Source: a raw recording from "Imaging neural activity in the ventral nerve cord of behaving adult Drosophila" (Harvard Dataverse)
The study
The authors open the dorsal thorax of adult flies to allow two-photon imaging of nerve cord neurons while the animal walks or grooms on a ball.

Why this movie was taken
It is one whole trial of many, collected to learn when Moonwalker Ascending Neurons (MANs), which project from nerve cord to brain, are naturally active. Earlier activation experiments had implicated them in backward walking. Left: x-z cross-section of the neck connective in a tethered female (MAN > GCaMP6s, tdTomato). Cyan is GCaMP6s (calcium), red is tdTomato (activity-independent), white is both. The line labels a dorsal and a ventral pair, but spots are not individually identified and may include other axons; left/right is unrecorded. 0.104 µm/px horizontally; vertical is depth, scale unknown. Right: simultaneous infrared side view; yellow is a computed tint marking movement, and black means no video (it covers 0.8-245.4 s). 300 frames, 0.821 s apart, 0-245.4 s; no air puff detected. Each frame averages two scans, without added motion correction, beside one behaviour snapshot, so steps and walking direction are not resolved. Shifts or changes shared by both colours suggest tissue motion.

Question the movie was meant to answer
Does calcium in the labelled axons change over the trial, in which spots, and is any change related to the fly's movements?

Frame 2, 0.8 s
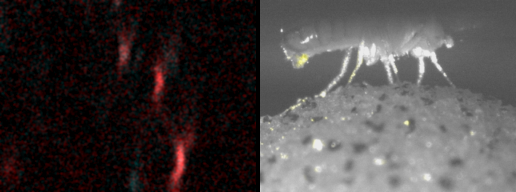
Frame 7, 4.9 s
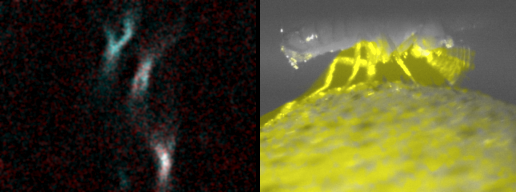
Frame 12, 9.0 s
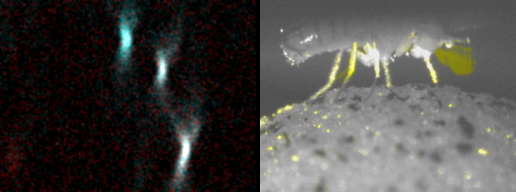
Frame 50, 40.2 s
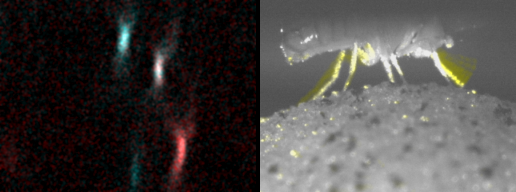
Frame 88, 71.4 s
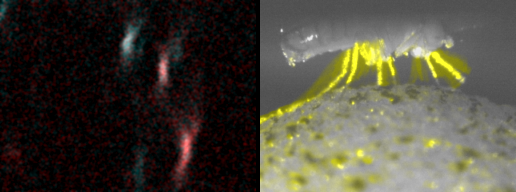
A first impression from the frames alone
The pair switches on seconds into a bout, after a long silent moving phase. Seen: strong leg and ball movement starts at about 46 s, yet the pair stays low until it more than doubles between 52.5 and 54.2 s. Similar shorter delays recur (about 2.5-4 s, for example before 124, 143, 176 and 239 s). Established: GCaMP6s normally reports strong firing sooner. Inference: the pair is driven by a later action within the bout or by slow integration, rather than by locomotor onset. The variable delay (over six seconds here) argues against a fixed timer and for a discrete event.

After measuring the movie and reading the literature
Moonwalker axons stay quiet as legs start moving
In one fly, two nerve fibres running from nerve cord to brain usually became active 1.6 seconds or more after leg movement began (41 of 45 bouts with a response), often as the abdomen also jerked; this may be the fly pushing on its ball, as the authors reported, but pushing could not be seen directly here.

What cannot be tested comes first: push force, leg angles and ball direction are not in this movie, so the cause of the delay is inferred.

The observation holds. In the cited bout legs and ball move from 46.0 s, the pair ratio falls and stays low, then jumps from 0.81 to 2.58 between 52.5 and 54.2 s with little change in red. Movement lulls and one small bump interrupt the gap. In this movie 17 of 18 bouts have an event, 16 of them at least 1.6 s after leg onset; over three movies of the same fly, 41 of 45. Averaging of two scans and sync error blur timing by a frame or two, too little to create these delays. The excerpt is the longest delay in the movie, so it is not typical; 2.5 s is. In a second fly 13 of 15 bouts responded within 0.73 s, though tissue motion there is severe. The delay is therefore shown in one of two flies.

Indicator lag explains little: the ventral spot, with the same indicator, leads in 24 of 44 bouts, but ties in 12 and lags in 8.

The reader proposed a later act or slow integration. For an act: 52 of 70 event onsets coincide with abdomen movement; in moving frames 51 of 67, against about 22 by chance within moving frames; 57 of 65 abdomen-movement onsets are followed by an event. Within moving frames drive follows the abdomen (r 0.49-0.76), not leg tint (-0.11 to 0.15), although that tint is near saturation. In 1757 the pair stays silent through several seconds of leg movement and rises as the abdomen tip extends.

Against an act: 14 of 45 first events lack abdomen movement; 7 of 22 abdomen onsets in 1757 have no event; cumulative leg tint at the event varies less than the delay (coefficient of variation 0.32-0.34 against 0.39-0.49), as integration predicts; ball tint carries the largest regression weight; ball height gave no sign of a push. Integration remains a live rival, at about 18%.

The nearest paper is the source (PMC6197219): dMAN events occur when flies extend six legs and push down. PMC10076225 reports MAN encoding of pushing, with weaker encoding of the walking that often accompanies it. If fly2 walks before it pushes, the delay follows. I rate a discrete act 70% likely, a push 55%.

What is left as new is modest: the onset alignment and an abdomen coincidence in one animal, which the second fly does not support. Mechanism and causal direction are untested.

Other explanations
1. Slow integration of movement (about 18%). For: tint convolved with a 3.5-5 s exponential predicts pair level at r 0.59 and 0.74 for legs in two movies, 0.44 in 1757, better than abdomen in main (0.48) and 1805 (0.61), worse in 1757 (0.60). Cumulative leg tint at first event has a smaller coefficient of variation than delay (0.34 vs 0.49, 0.32 vs 0.41, 0.32 vs 0.39), as an accumulator predicts. In regression, ball tint has the largest weight in all three movies (0.85, 0.78, 0.56; abdomen 0.28, 0.32, 0.52), with a negative leg weight in collinear terms. Against: rises take 1-2 frames, 4/16 bouts in 1757 have no event, and events coincide with abdomen movement beyond the within-bout null.
2. Abdomen-specific drive rather than push (about 8%): not separable in fly2; fly4 argues it is not required.
3. Indicator lag only (about 2%): the variable, multi-second delays and rapid rises oppose it; the ventral spot leads in 24/44 bouts but ties or lags in 20.
4. Motion artefact (about 3%): events coincide with displacement, but the ratio decays over 3.3-5.8 s in still periods, and the abdomen relation holds in low-displacement moving frames (r 0.52-0.60).
5. Backward walking or another act with no visible abdomen sign: untested, within the 70% for a discrete act.

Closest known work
PMC6197219 (opened): same line and dataset; reports dMAN events with ball pushing. Nearest paper. Left as new: the movement-onset alignment (41/45 delayed events, one fly) and the abdomen coincidence (52/70 events, one fly).
PMC10076225 (opened, passages only): MANs encode pushing and backward walking prominently, forward walking weakly, and forward walking often co-occurs with pushing. This would predict a pair that ignores part of a walking bout. No delay or MAN-abdomen relation in the passages read; its extended figures and supplementary data were not seen.

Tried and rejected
- Ball-edge height as push readout: no consistent relation, so push has no support of its own here.
- First abdomen tint per bout as timing predictor: corr 0.91, 0.48, -0.12.
- Abdomen in fly4: null at tint >40 (-0.08, -0.02), weak at >8 (0.16, 0.15); a check also null (-0.07).
- Leg tint as predictor over all frames: significant in all three fly2 movies (0.41, 0.44, 0.24), lost within moving frames.
- Hind-leg tint leaking into the abdomen ROI: weaker than abdomen in a check but not zero (0.37, 0.40, 0.19 at lag 0).
- Decay 1.65-6 s: abdomen r 0.49-0.51, 0.51-0.55, 0.65-0.68.
- Event and abdomen thresholds varied (9 settings): coincidence above null in every one (weakest p=0.028). At drive >0.2 and the top 20% of abdomen movement only 11/27 main onsets coincide.
- Signed walking direction and joint kinematics: not possible.

